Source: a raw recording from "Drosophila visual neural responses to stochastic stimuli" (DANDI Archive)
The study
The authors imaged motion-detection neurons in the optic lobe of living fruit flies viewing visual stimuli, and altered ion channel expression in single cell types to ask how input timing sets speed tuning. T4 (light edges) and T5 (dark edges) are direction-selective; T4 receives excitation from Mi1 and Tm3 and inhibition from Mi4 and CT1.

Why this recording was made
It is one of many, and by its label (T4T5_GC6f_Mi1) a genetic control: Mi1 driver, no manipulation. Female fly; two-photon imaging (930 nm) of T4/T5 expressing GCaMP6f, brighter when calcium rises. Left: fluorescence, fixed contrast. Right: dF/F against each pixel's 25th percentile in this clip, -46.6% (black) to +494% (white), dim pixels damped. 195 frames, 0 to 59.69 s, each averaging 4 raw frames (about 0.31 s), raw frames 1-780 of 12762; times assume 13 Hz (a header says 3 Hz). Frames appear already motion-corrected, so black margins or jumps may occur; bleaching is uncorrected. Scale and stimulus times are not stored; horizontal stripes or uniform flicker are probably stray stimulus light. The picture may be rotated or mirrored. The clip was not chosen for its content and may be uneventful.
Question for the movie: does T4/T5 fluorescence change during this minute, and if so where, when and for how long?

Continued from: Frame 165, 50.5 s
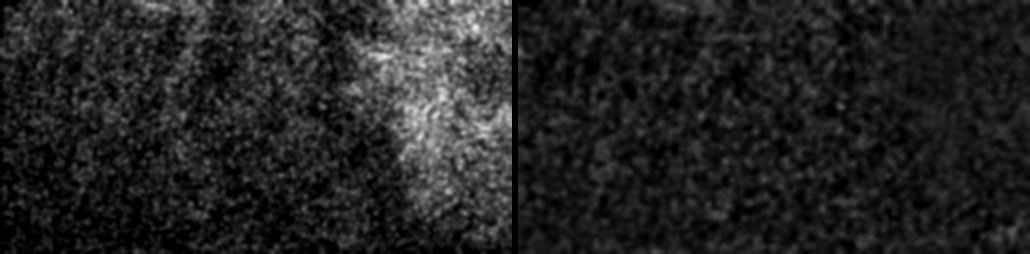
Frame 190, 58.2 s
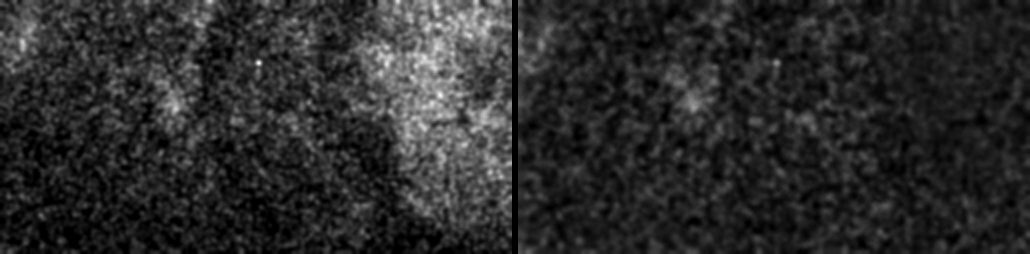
The T4/T5 neurites begin another calcium rise after a quiet spell of several seconds, and so far it is modest. Nothing above flicker persists from 50.5 through 56.0 s. A diffuse patch then brightens from 56.6 s at the upper field corner farthest from the dense neuropil. At 57.5-57.8 s two more diffuse patches join it, one beside the neuropil and one between. By 58.2 s the corner patch persists weakly and the intermediate one is the clearest focus. Being connected and lasting over several frames, these are probably real calcium entry, unlike the single sharp speck.

The same three places were active at 8.3-10.2 s, about 48 s earlier, with a similar pattern, so the same columns are probably being re-excited. The second strong response also began at that far corner. The near-simultaneous sites do not show travel.

The background dF/F lifts everywhere, neuropil included, which suits stray light from a brightening screen better than a shared response. It rose in the same way before the first strong sweep. A repeating stimulus cycle is therefore a good explanation, though the stimulus times are unknown.

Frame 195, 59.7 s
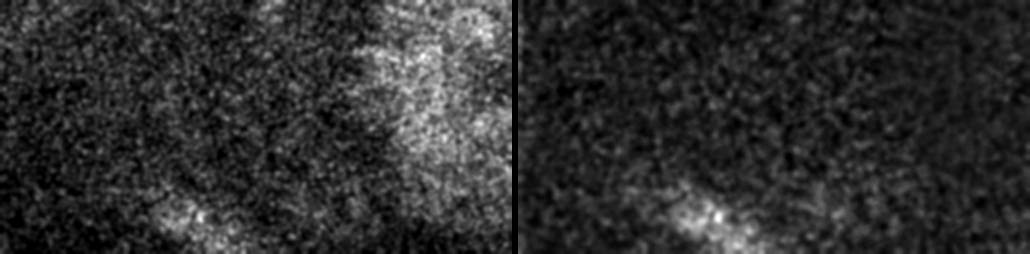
A different group of T4/T5 neurites now has a strong calcium rise, while the sites active at 58.2 s return to rest. The far-corner patch and compact focus fade by about 58.8 s, and a weak patch nearer the dense neuropil appears around 59.1 s and is nearly gone 0.3 s later. Calcium then rises at the margin opposite the upper one at 59.4 s. By 59.7 s this has become a thick oblique cluster several times above baseline, with one nearly saturated swelling, lying farther into the field.

The cluster starts at the same margin, in the same band of neurites, as the first strong sweep at 11.4 s, 48 s earlier, and follows the same weak prelude. The neuropil stays in register, so tissue movement is an unlikely source. The same columns are probably being driven again by the same stimulus, although two frames show only the start of any sweep.

The clip ends before this response decays, so its duration is unknown. Across the minute, T4/T5 calcium does change, in brief sweeps of about 2-3 s within view, almost entirely outside the dense neuropil; their stimulus is not recorded.

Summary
T4 and T5 neurons compare excitatory and inhibitory inputs from neighbouring points in space. In other work, preferred motion depolarises them, calcium enters and GCaMP6f brightens. Here T4/T5 neurites beside a densely labelled neuropil alternated long quiet periods with brief sweeps of calcium.

Weak activity at 8.3-10.2 s preceded a strong sweep from 11.4 to 13.8 s, from the lower to the upper margin. A second, about half as strong, ran the same way at 23.4-25.8 s. Activity at 32.0 s in the far corner preceded a strong sweep in the reverse direction, 32.9-35.1 s. A weaker one ran that same reverse way at 44.9-47.1 s. At 56.6-58.5 s the weak early pattern returned, and at 59.4 s a strong cluster entered again at the lower margin, still active as the clip ended. Each sweep crossed the field in about 2.2-2.5 s at steady pace, while single sites stayed bright for about 0.6 s. Tissue displacement was at most about 3% of the field height, far too small to carry the signal.

Successive excitation of neighbouring columns by moving edges is the best explanation.

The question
Yes: T4/T5 fluorescence changes, and the movie answers where, when and for how long, apart from the cut-off last response. The near-silent frame at 29.5 s contrasts with connected, bright neurites at 12.6, 25.2, 34.5 and 46.2 s. Responses lie mainly in the dim territory beside the dense neuropil, whose border alone showed a weak travelling rise during the first sweep. In two other flies of the dataset, one of them also an Mi1 control, sweeps run in the same directions within about 0.6 s of these times, so they follow a shared stimulus programme. Cell type, exact stimulus and any effect of the Mi1 driver cannot be determined.

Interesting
1. The two directions of travel use neighbouring curved bands: the first and second sweeps overlap each other, as do the third and fourth, but the pairs overlap little. These may be adjoining direction layers of the lobula plate; in other work layer 3 prefers upward and layer 4 downward motion (PMC5582866). The separation is secure, the layer identity a guess. Layer-specific drivers and recorded edge directions would test it.

2. Background light rises with the stronger sweeps, stays high through quiet, and falls with the weaker ones. Stray screen light would do this if bright edges alternate with dark ones, making the strong sweeps mainly T4 and the weak ones mainly T5. This is plausible, not shown. The stimulus log, or T4-only and T5-only labelling, would settle it.

3. The dense neuropil has high resting fluorescence but little dF/F change. It may hold unstimulated neurites, cell bodies, or so much indicator that small rises are masked. The contrast is secure, its cause uncertain. A structural marker and a second focal plane could separate these.

